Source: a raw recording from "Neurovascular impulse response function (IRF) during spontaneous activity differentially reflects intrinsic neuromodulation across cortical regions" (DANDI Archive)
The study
The authors use widefield imaging of dorsal cortex in awake, head-fixed mice to ask whether the coupling between spontaneous neuronal activity and haemodynamics depends on neuromodulation by norepinephrine or acetylcholine.

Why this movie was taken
It is one of many resting-state recordings, not chosen for its content; no stimulus is given. The female Thy1-jRGECO1a mouse has windows over both hemispheres, anterior up (the picture may be rotated or mirrored). Left: population neuronal calcium (jRGECO1a). Middle: acetylcholine (GRAB-ACh). Right: total haemoglobin, i.e. blood volume from reflectance. Brighter is more, relative to each pixel's median over the clip; black is outside the exposed cortex. Single cells are not resolved. 181 frames cover 54 s, 0.3 s apart; in the middle and right panels every second frame is interpolated. Fluorescence was corrected for haemoglobin absorption, but vessel artefacts can remain; motion and bleaching were not corrected. Smoothed; contrast is particular to this movie. Spatial scale not recorded. Pupil (recording median 25% of eye diameter) is mostly 14-23%, but 25-26% at 12-18 s; whisking and body movement vary throughout, mostly above their recording medians, and dip near 8-10 and 32-34 s.

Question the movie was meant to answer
How do calcium, acetylcholine and blood volume vary across the cortex at rest, and how do they relate to each other and to arousal?

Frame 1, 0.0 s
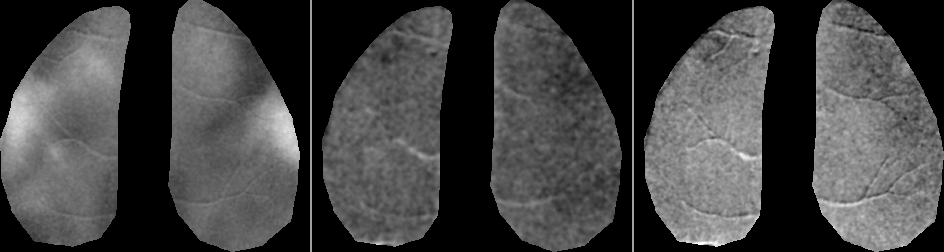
In this awake mouse's dorsal cortex, excitatory neurons, axons from the basal forebrain and blood vessels interact while no stimulus is given. Thy1-driven jRGECO1a reports calcium summed over many neurons, mostly pyramidal cells and their processes. GRAB-ACh reports acetylcholine outside cells, known from other work to rise with arousal and movement. Total haemoglobin follows vessel diameter: active neurons and their neighbours, together with neuromodulators, relax or constrict arterioles, so blood volume normally lags activity by about a second. The recording probes whether that coupling is fixed or shifts with brain state.

At this moment neuronal activity is regional and roughly symmetric. Populations along both lateral margins, about midway front to back, have high calcium, while a band just anterior and medial to the right-hand one is low. The position suggests lateral somatosensory cortex, perhaps whisker or face areas driven by ongoing whisking, with callosal or shared thalamic input pairing the hemispheres; this is a guess. Acetylcholine shows no matching hotspots and is rather even, so the release level does not explain the calcium pattern. Blood volume shows no matching lateral rise either, possibly because the vessels have yet to respond. Thin lines along surface vessels, repeated in all panels, probably reflect slight motion or residual absorption rather than transmitter release.

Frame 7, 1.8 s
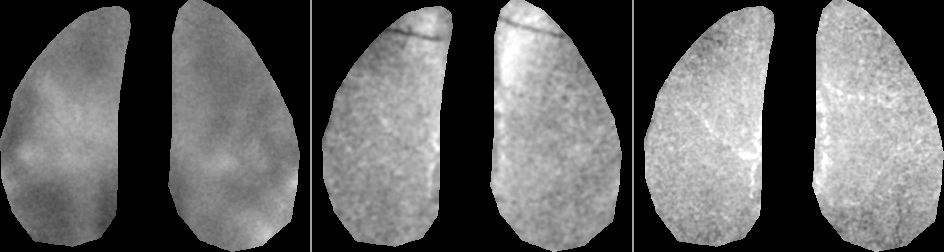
Basal forebrain axons appear to be releasing acetylcholine across dorsal cortex, most strongly in the frontal-medial region, probably secondary motor cortex. GRAB-ACh stays low until about 0.6 s, rises over medial and posterior cortex by 1.2 s with the steepest climb in the right frontal-medial area, and reaches lateral cortex by 1.8 s. Ongoing movement or whisking could drive this, though the pupil remains fairly small.

Excitatory populations behave differently. The paired lateral calcium peaks collapse within about a second, left anterior-lateral calcium is very low at 0.9 s, and then medial and posterior populations of both hemispheres fire together at 1.2-1.5 s before fading into shifting patches. Calcium shows no sustained frontal peak matching acetylcholine, so the transmitter is not simply following local pyramidal activity.

Blood volume dips at 1.2 s and rises broadly by 1.8 s, strongest in medial mid-cortex. Because acetylcholine rose while blood was still falling, haemoglobin correction alone is unlikely to explain it, although the shared midline rim may be vascular contamination. The blood peak overlaps part of the 1.2 s burst, but the lag is short and the maps match poorly, so arterioles may equally be answering earlier activity or cholinergic drive.

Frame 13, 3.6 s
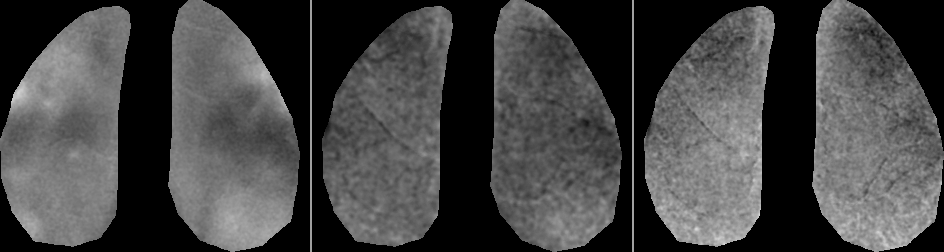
Excitatory populations fire a brief, roughly bilateral burst. Posterior-lateral calcium, probably in visual or adjacent association cortex, starts to rise by 2.1 s, strengthens in both hemispheres at 2.4 s and peaks at 2.7 s, more broadly on the left. At the peak, a compact left patch and an oblique right band, perhaps whisker or limb somatosensory cortex, join in. About half of this remains at 3.0 s, left posterior-lateral firing lingers until 3.3 s, and by 3.6 s mid-cortex on both sides is low. Callosal links or shared thalamic drive could produce the pairing.

Acetylcholine dips at 2.4 s, recovers at 3.0 s, most frontally, and then falls broadly by 3.6 s, suggesting clearance by acetylcholinesterase and less release. These steps are quick, so my earlier reading of frontal release is less secure: motion or residual absorption may contribute.

Blood volume falls most in frontal and anterior-lateral cortex and least posteriorly. Posterior blood does not rise, but its slower loss after the posterior burst is consistent with a delayed local response holding it up; one episode cannot establish coupling.

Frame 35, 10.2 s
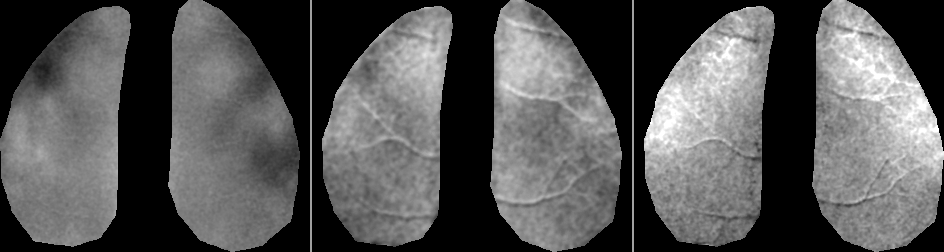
Arterioles across frontal and lateral cortex of both hemispheres probably dilate about a second after the neurons there fire. Calcium sinks nearly everywhere at 9.0 s, leaving paired lateral foci; within 0.3 s frontal, lateral and mid-cortical populations on both sides fire strongly (9.3-9.6 s), while posterior cortex stays out, and by 9.9 s the burst is over. Blood volume, near baseline at 9.6 s, is high by 10.2 s in the same frontal and lateral territory but flat posteriorly, so time and place both fit neurovascular coupling. The sudden switch from quiet to firing suggests shared thalamic or callosal drive.

An earlier cycle is broader: anterior-lateral and posterior sites fire at 6.6-6.9 s and mid-cortex at 7.2 s, then blood volume peaks across both hemispheres at 8.4 s.

The mediolateral vessels that shine at 10.2 s widen toward the midline, as veins draining to the sagittal sinus do, and their paired edges indicate displacement. At 5.4 s, during the strongest body movement so far, these trees turned dark near the midline, perhaps as veins briefly emptied.

Acetylcholine is low around 4.2 s and rises frontally between 9.6 and 10.2 s, as the movement lull ends. Shared arousal drive is plausible, but blood rises there too and vessels are bright in GRAB-ACh, so over-correction is possible.

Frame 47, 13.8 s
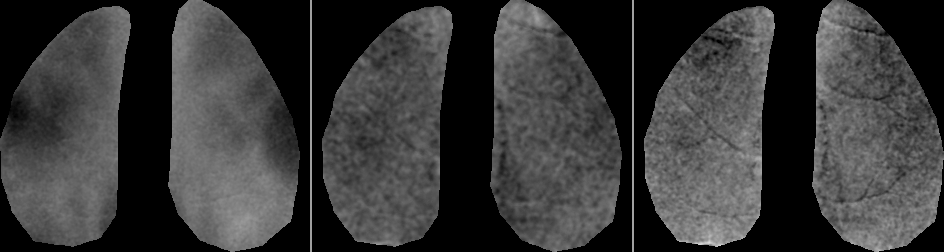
Blood vessels over frontal and lateral cortex complete a dilation and then lose volume in steps. Blood volume peaks at 10.8 s, strongest frontally, drops by 11.4 s and partly recovers at 12.0 s. At 12.6 s blood leaves a strip along the midline and the venous trees that widen into it, while lateral tissue loses far less; it returns by 13.2 s, and by 13.8 s frontal and anterior-lateral cortex are low on both sides. Strong body movement accompanies the midline loss, so a brief squeeze on veins draining to the sagittal sinus is my guess. The last fall could be arteriolar recoil, or noradrenaline as the pupil enlarges from 12 s, although noradrenaline can lower or raise cortical flow in other work [PMC12516802].

Excitatory populations fire in paired frontal patches at 10.8 s, then in a burst across both hemispheres at 12.9 s, strongest in medial mid-cortex, perhaps limb sensorimotor areas, and in posterior cortex. By 13.8 s both lateral margins are low. The dilation was under way before the 10.8 s firing and better fits the 9.3-9.6 s burst.

Acetylcholine stays relatively high in right frontal-medial cortex until 13.2 s, then is low almost everywhere despite the larger pupil, so at this moment it does not follow pupil size. Vessels also flash bright or dark within 0.6 s in several signals, implying motion.

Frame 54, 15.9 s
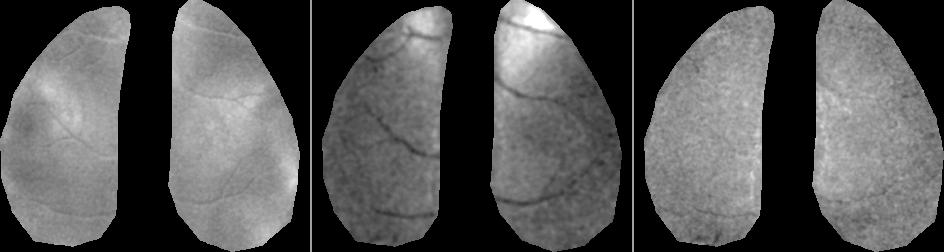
Excitatory populations of both hemispheres quieten almost together and then burst. Calcium is first high at the paired lateral margins (14.1-14.4 s); at 14.7 s it drops nearly everywhere, about 5% below median on average, leaving only a left anterior-lateral focus and a right lateral one; by 15.0 s mid-cortex on both sides fires while the margins are low, fading through 15.3-15.6 s. A brief withdrawal of excitation before a synchronous burst is plausible, as at 9.0 s. The loss is abrupt for jRGECO1a, whose signal halves in about 0.39 s in vivo [PMC4846379], so lighting or correction error may exaggerate it, though blood volume has no matching step.

Basal forebrain axons probably deliver a fast pulse of acetylcholine to frontal cortex. GRAB-ACh falls to its lowest at 15.0 s, especially frontally and laterally, then climbs within 0.6 s in frontal-medial cortex of both hemispheres, more on the right, and stays high at 15.9 s. Blood volume has no matching frontal focus, so this peak is harder to blame on haemoglobin correction; it strengthens the frontal release I doubted at 3.6 s. The trough is less secure, because blood was also low frontally and vessels stand out dark.

Arterioles probably relax again: blood volume recovers broadly by 15.3-15.9 s, too soon to be a usual response to the 15.0 s burst, though earlier firing could contribute.

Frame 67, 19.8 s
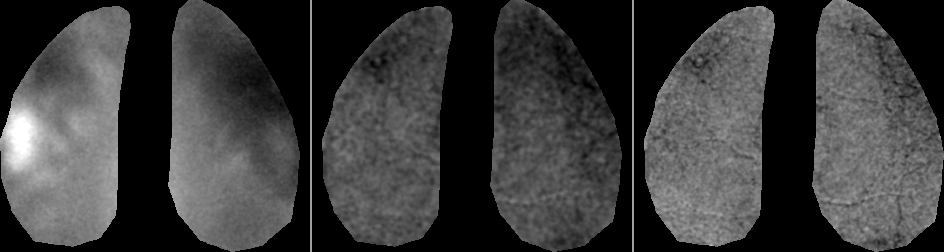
Excitatory neurons in one lateral cortex fire strongly without a partner across the midline, breaking the paired pattern. Oblique mid-cortical bands had fired bilaterally at 16.5 s, then mainly on the right at 18.0-18.6 s, and both anterior-lateral margins at 19.2 s. By 19.8 s left lateral calcium is intense while right anterior-lateral calcium is low. One-sided whisker or face input is a plausible guess; interhemispheric inhibition is possible but untested.

Frontal acetylcholine probably clears as release wanes: its focus shrinks by 17.1 s, disappears at 18.0 s, briefly returns at 18.6 s and is lost again, with the pupil smaller after 18 s.

Arterioles probably dilate, then constrict: blood volume is highest at 16.5-17.1 s, a plausible lag after the 15.0 s burst, and falls frontally by 18.0 s. At 19.8 s, low right anterior-lateral calcium, acetylcholine and blood may share a state change or imperfect correction. Vessels flipping contrast make motion a concern.

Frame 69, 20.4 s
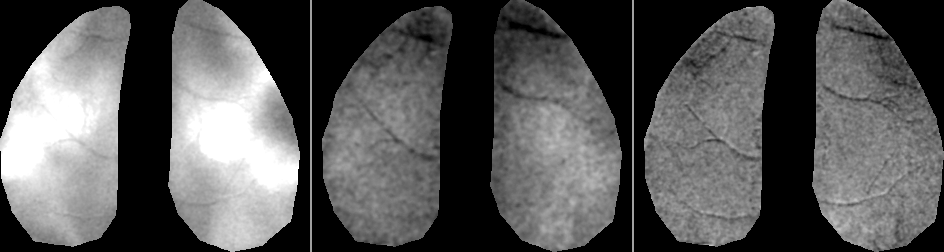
Excitatory populations fire the strongest bilateral burst described so far. The left lateral focus collapses by 20.1 s, when frontal and left lateral calcium is low, then within 0.3 s activity surges in paired mid-cortical patches continuous with both lateral margins. This restores the pairing, so the one-sided event was only a brief departure. The fast switch suggests synchronous thalamic or callosal drive to somatosensory cortex, probably as the mouse moves: mediolaterally running vessels turn dark together, consistent with brain displacement. A pocket at the right lateral margin stays lower, so the surge is not uniform brightening.

Acetylcholine also rises, most in right mid-to-posterior cortex and only modestly on the left, while the frontal pole is low, unlike the earlier frontal pulses. Local cholinergic release during movement is plausible, but overlap with the right calcium burst allows optical crosstalk; interpolation hides which rose first.

Blood volume barely changes, so arterioles have not yet visibly responded, as expected this soon after the burst.

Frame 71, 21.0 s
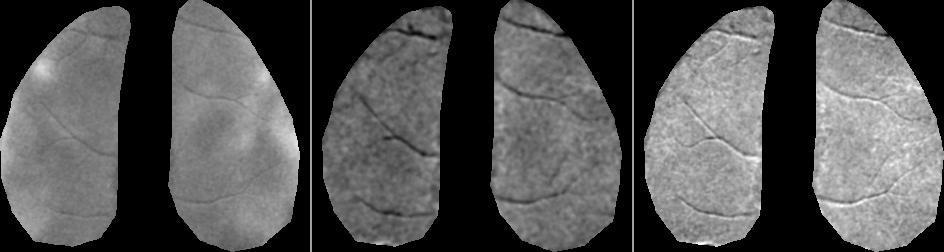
The excitatory populations stop firing together almost as abruptly as they began. The lateral margins lose most of their calcium by 20.7 s, while mid-cortex and right posterior cortex still hold roughly half, including a left oblique band. By 21.0 s mid-cortex is back near its median, and a small left anterior-lateral focus and the right lateral margin, including the pocket spared by the burst, are relatively active. Feedback inhibition or loss of thalamic drive could end the burst. The marginal fall is fast for jRGECO1a, so motion may exaggerate it.

Acetylcholine loses its right mid-to-posterior peak by 21.0 s. Clearance is possible, but the fall alongside calcium keeps crosstalk plausible.

Arterioles probably begin to dilate: blood volume rises across both hemispheres by 21.0 s, including frontal and lateral cortex. This could be an early response to the burst or a later one to the 19.2-19.8 s firing, but its breadth suggests shared drive. Residual blood absorption may deepen both fluorescence drops, and vessels with paired bright and dark edges indicate motion.

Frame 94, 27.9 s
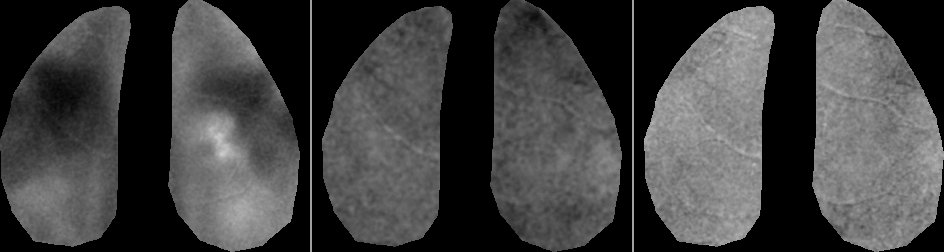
Arterioles over both hemispheres probably finish answering the 20.4 s burst. Blood volume peaks at 21.6 s, 1.2 s after it, and fine branches reaching in from the right lateral margin brighten, as pial arteries from the middle cerebral artery would. At 22.8 s the midline venous trees darken during strong body movement; blood then recovers at 23.4-24.6 s, dips, and is slightly raised by 27.0 s.

Basal forebrain axons probably release two frontal pulses of acetylcholine, at 22.8 and 24.0 s, strongest on the right. The second spreads widely; the first comes as blood is low, so correction could shape it. Levels are low by 25.8 s and again frontally at 27.9 s.

Excitatory populations settle to modest patches by 24.6 s, then swing widely. Calcium sinks at 25.2 s while right lateral firing persists, rises at both margins at 25.5 s and across mid and posterior cortex at 26.1 s, and by 26.7 s paired mid-cortical areas are low, perhaps through inhibition. The right lateral margin fires intensely at 27.3-27.6 s. At 27.9 s left mid-to-lateral cortex is deeply low, the right low is a narrower anterior-lateral band, and a compact right mid-cortical focus, possibly limb somatosensory, is active without a left partner. Low cholinergic tone favours large synchronous fluctuations in other work, which fits, though the 20.4 s burst came with an acetylcholine rise.

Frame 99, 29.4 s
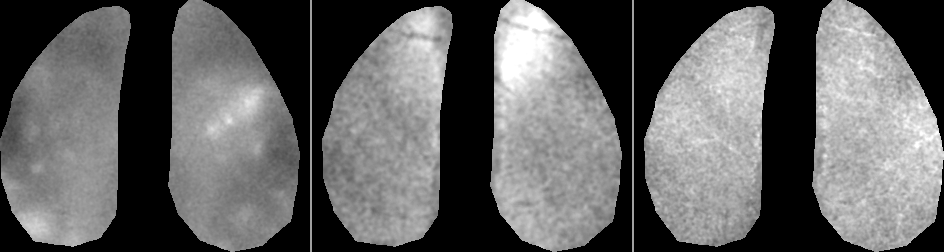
Basal forebrain axons probably deliver the strongest right frontal acetylcholine pulse described so far, slightly above that at 24.0 s. GRAB-ACh is lowest frontally at 28.2 s, recovers broadly with faint frontal-medial patches by 28.8 s, then surges there by 29.4 s, most on the right. Blood volume rises only diffusely, so haemoglobin over-correction explains this focus poorly. Frontal calcium is unremarkable at 29.4 s but was modestly raised at 29.1 s, so frontal neurons may have been recruited just before. The pulse is perhaps tied to movement, though the pupil remains small.

Excitatory populations fire in sequence beforehand. The right mid-cortical focus fades by 28.2 s as a left counterpart ignites, so the 27.9 s focus had a delayed partner. Alternating limb input is a plausible guess. Firing then moves to both lateral margins at 28.8 s, with a left frontal patch, and at 29.1 s spreads as a moderate rise over frontal-medial and mid-cortex while the margins quieten. At 29.4 s a right oblique band fires alone while the margins are low.

Arterioles probably start to dilate: blood volume rises across both hemispheres by 29.4 s, without matching these foci.

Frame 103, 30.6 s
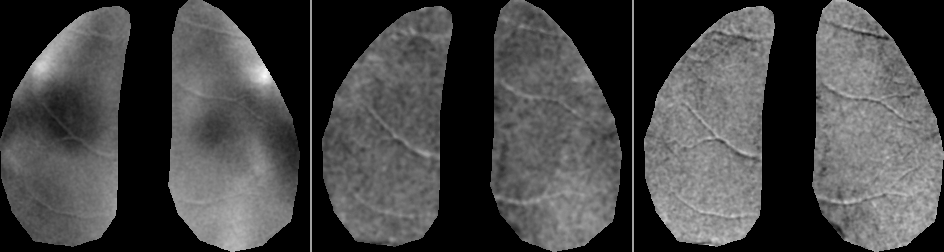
Acetylcholine in frontal cortex falls as fast as it rose: the strong GRAB-ACh pulse is gone by 30.0 s, and frontal levels stay low at 30.6 s. Acetylcholinesterase and halted release could clear it, but losing it within one 0.6 s sample seems fast for clearance alone. Surface vessels turn sharp with paired bright and dark edges in all signals from 29.7 s, suggesting brain displacement that lasts through 30.6 s, so my release reading at 29.4 s is less secure.

Excitatory populations move from the oblique band to paired anterior-lateral and posterior-lateral sites by 29.7 s, quieten by 30.3 s, then fire intensely in both anterior-lateral areas at 30.6 s, while mid-cortex behind them falls low, deepest on the left. Orofacial movement is a plausible guess; inhibition or lost thalamic drive could silence the neighbours.

Arterioles probably recoil: blood volume is still raised at 30.0 s and is back slightly below baseline by 30.6 s, without matching these foci or lows. Right posterior acetylcholine is relatively high where blood is low nearby, so incomplete haemoglobin correction is possible.

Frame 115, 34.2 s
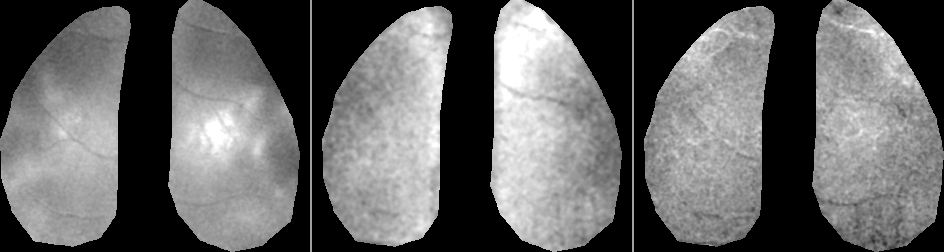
Basal forebrain axons probably release acetylcholine across dorsal cortex in the strongest, broadest pulse so far. GRAB-ACh is lowest at 33.0-33.6 s, especially frontally, during the movement lull, then surges by 34.2 s as the lull ends, most in right frontal-medial cortex. The earlier lull also ended with a frontal rise, so renewed movement is a plausible drive. Blood volume shows no matching frontal focus, though dark vessel lines in GRAB-ACh still suggest motion.

Excitatory populations fire a medial-to-posterior bilateral burst at 31.2 s, then by 32.4 s fall low in mid-to-lateral cortex, deepest on the right, while anterior-lateral foci persist. Paired mid-cortical patches ignite at 33.0 s and persist on the right through 34.2 s, as the left weakens. Since they start within the lull, movement alone explains them poorly.

Arterioles probably dilate by 31.8-32.4 s, a usual lag after the burst but more widespread. The right anterior-lateral focus recurs in all three signals, so coupling or incomplete correction is possible there.

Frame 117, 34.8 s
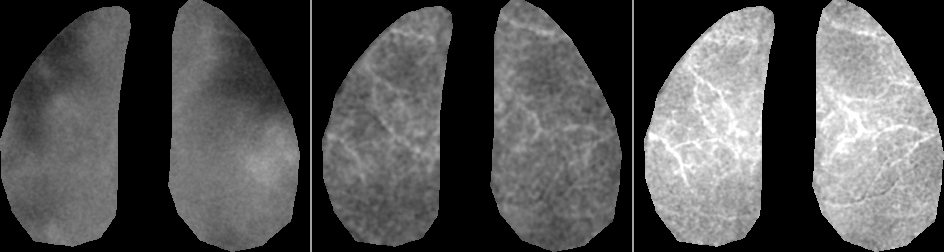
Arterioles across both hemispheres probably dilate together. Blood volume rises broadly by 34.8 s, most in mid-cortex, and branching trunks reaching in from both lateral margins brighten along their length. They taper inward from the margins and differ from the mediolateral vessels that widen toward the midline, so branches of the middle cerebral artery are the likely identity; similar fine branches brightened at 21.6 s, 1.2 s after the 20.4 s burst. Paired edges on a right posterior vessel still indicate some motion. The lag of nearly 2 s after mid-cortical firing began at 33.0 s, and the mid-cortical peak, suit neurovascular coupling, and a bright fork lies near the right focus, but the breadth suggests added arousal drive.

Excitatory populations there stop firing: the right focus is gone by 34.5 s as the right lateral margin briefly activates. Both anterior-lateral areas then fall low, perhaps through inhibition or lost input, without a matching local drop in blood.

Acetylcholine drops everywhere within one 0.6 s sample, fast for clearance alone, so the 34.2 s release reading is less secure. Bright vessels in GRAB-ACh suggest over-correction, which would not explain the fall.

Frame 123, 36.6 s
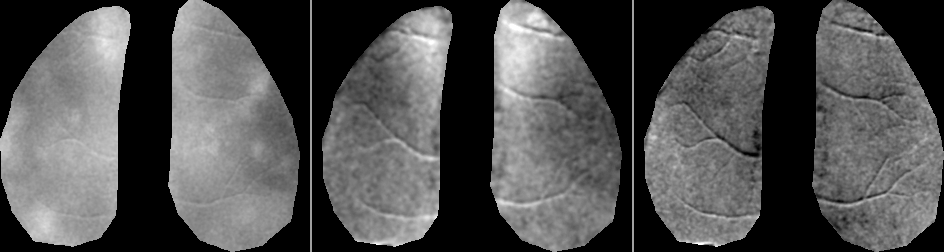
Excitatory populations at the two lateral margins take turns leading before firing together. Calcium rises along the left margin at 35.1 s and the right at 35.4-35.7 s; at 35.7 s left frontal-lateral cortex is deeply low. Both margins fire at 36.0 s, more on the left, and both anterior-lateral areas peak at 36.3 s. Paired mid-cortical areas stay low until 36.6 s, when activity evens out, leaving left frontal-medial and posterior-lateral patches. Alternating whisker or face input is a plausible guess; inhibition or lost thalamic drive could explain the lows.

Basal forebrain axons possibly release acetylcholine again in frontal-medial cortex. GRAB-ACh is near baseline and even until 36.0 s, then rises there by 36.6 s, most on the right, after the lateral firing.

Blood volume holds until 36.0 s while the lateral branches fade, then falls broadly by 36.6 s, in the same sample as the strongest paired vessel edges so far. Arterioles may have recoiled, but displacement could produce both this dip and part of the acetylcholine rise. Falling absorption could also brighten GRAB-ACh, although the fall is less focal than the rise. Mediolateral vessels, dark in blood volume yet bright in GRAB-ACh, again suggest imperfect correction and motion.

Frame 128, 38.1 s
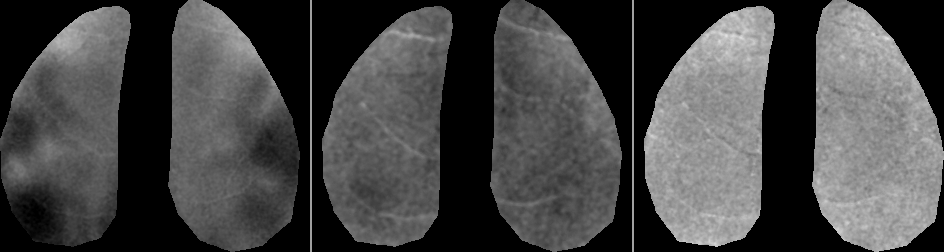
Excitatory populations pass from alternating lateral firing into paired lateral and posterior-lateral silence. Left posterior-lateral calcium, patchily high at 36.9 s, drops as both lateral margins fire at 37.2 s, more strongly on the right. By 37.8 s the left margin has gone low while adjacent mid-cortex and the right margin are active. At 38.1 s both margins and both posterior-lateral areas are low, deepest at the left posterior-lateral site, with a small left lateral focus surviving between the lows. Withdrawn thalamic drive or inhibition after firing could do this; evenly high blood volume makes absorption an unlikely cause.

Blood volume returns within one 0.6 s sample by 37.2 s, so most of the rise only reverses the 36.6 s dip. Frontal and anterior-lateral cortex, however, end above their 36.0 s level while mid and posterior cortex do not. That is the territory that fired at 36.3 s, about a second earlier, so arterioles there probably dilate locally.

Frontal acetylcholine largely drops by 37.2 s and is low everywhere by 37.8 s. Clearance could contribute, but its fall mirrors the blood rise and vessels in GRAB-ACh briefly turn dark, so under-corrected absorption or motion makes my 36.6 s release reading less secure.

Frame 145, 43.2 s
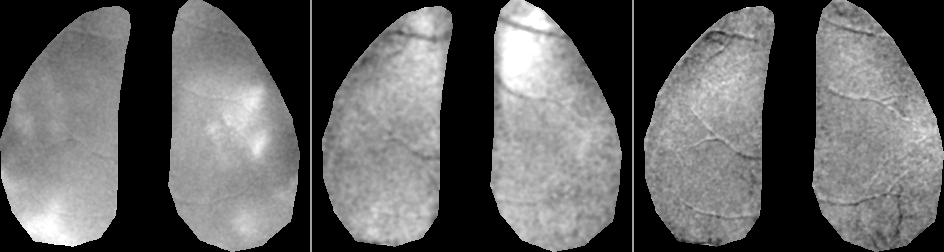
Basal forebrain axons probably release acetylcholine in repeated frontal-medial pulses, and the last rivals the strongest so far. GRAB-ACh rises there at 39.0 and 40.8 s, is lowest at 40.2 and 42.6 s, then surges by 43.2 s, far more on the right, with no matching blood-volume focus. The right focus ends abruptly at a surface vessel, which diffusing transmitter should not respect, so motion or uneven optics may shape it.

Excitatory populations alternate partly in step: the right mid-cortical band fires at each rise, weakly at 40.8 s and with posterior foci at 43.2 s that are strongest on the left, whereas both anterior-lateral areas fire at 39.9 s as acetylcholine falls and right mid-cortex sinks deeply at 40.2 s. Left lateral and mid-cortex fire at 42.0 s without an acetylcholine pulse. Similar pairings at 29.4 and 34.2 s suggest a recurring behavioural state, perhaps limb versus orofacial movement, or a shared displacement.

Arterioles probably dilate by 41.4 s, most in frontal and anterior-lateral cortex, a usual lag after those areas fired at 39.9 s, then recoil by 42.3 s. Paired vessel edges at 40.8 and 43.2 s keep motion a concern.

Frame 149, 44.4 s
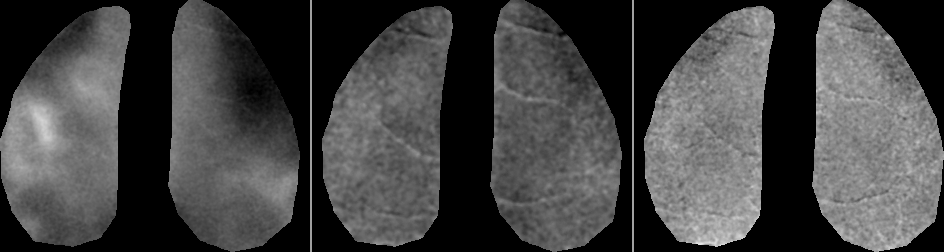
Excitatory populations pass from firing to silence within one 0.3 s frame, most deeply in right anterior-lateral cortex. The right mid-cortical burst fades by 43.5 s as both lateral margins activate. Paired anterior-lateral foci fire at 44.1 s, the left more broadly, then by 44.4 s the right site and its surroundings fall very low, with a smaller low on the left. A compact left lateral focus fires without a clear right partner. Inhibition or lost thalamic drive is plausible, but the drop is fast for jRGECO1a, so motion may exaggerate it.

Acetylcholine declines in two steps: the frontal peak roughly halves by 43.8 s, leaving the whole cortex moderately high, and by 44.4 s levels are low almost everywhere. This slower fall suits clearance after release better than the single-sample collapses at 30.0 and 34.8 s.

Blood volume rises broadly by 43.8 s, then settles by 44.4 s, so arterioles may dilate briefly. The vessels that brighten are mainly the mediolateral ones, with paired edges, so displacement contributes. Blood and acetylcholine are also slightly low at the right anterior-lateral site, as at 19.8 s; over-correction could contribute there, but the small blood change hardly explains the deep calcium loss.

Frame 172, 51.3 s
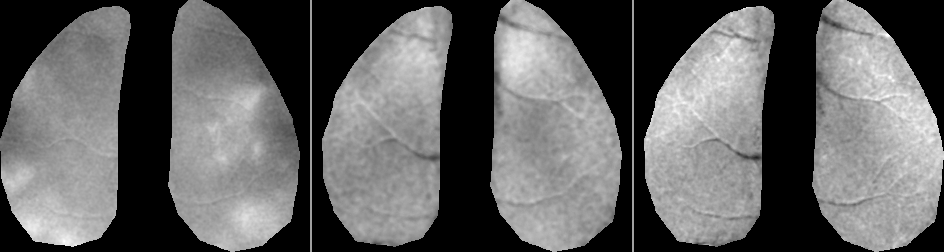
Excitatory populations alternate between lateral and mid-cortical firing. Right anterior-lateral calcium recovers by 44.7 s in a brief bilateral burst, then is low again at 45.6 s. Paired anterior-lateral foci fire at 46.2-46.5 s while the margins behind them sink; at 46.8 s the right margin is deepest as a right mid-cortical focus and posterior cortex become active. Both margins fire from 48.9 s, most intensely at 49.8-50.1 s, with patches extending medially, perhaps across whisker and face cortex. By 51.3 s they have quietened, leaving posterior foci and right mid-cortical patches.

Basal forebrain axons probably release acetylcholine in a small right frontal pulse at 45.0 s and a broad rise by 51.3 s, most in right frontal-medial cortex. Mid-cortical firing accompanies the later rise, but at 46.8 s similar firing occurred with very low frontal acetylcholine, so that pairing is not obligatory.

Blood redistributes before the end: at 51.0 s it is low in a midline strip and its venous trees while anterior-lateral cortex is raised, during strong body movement, as at 12.6 and 22.8 s. By 51.3 s blood volume is rising broadly. Lateral firing 1-2 s earlier suits local arteriolar dilation and the wider rise suggests shared drive. Acetylcholine and blood share vessel lines, so over-correction or motion could inflate the release.

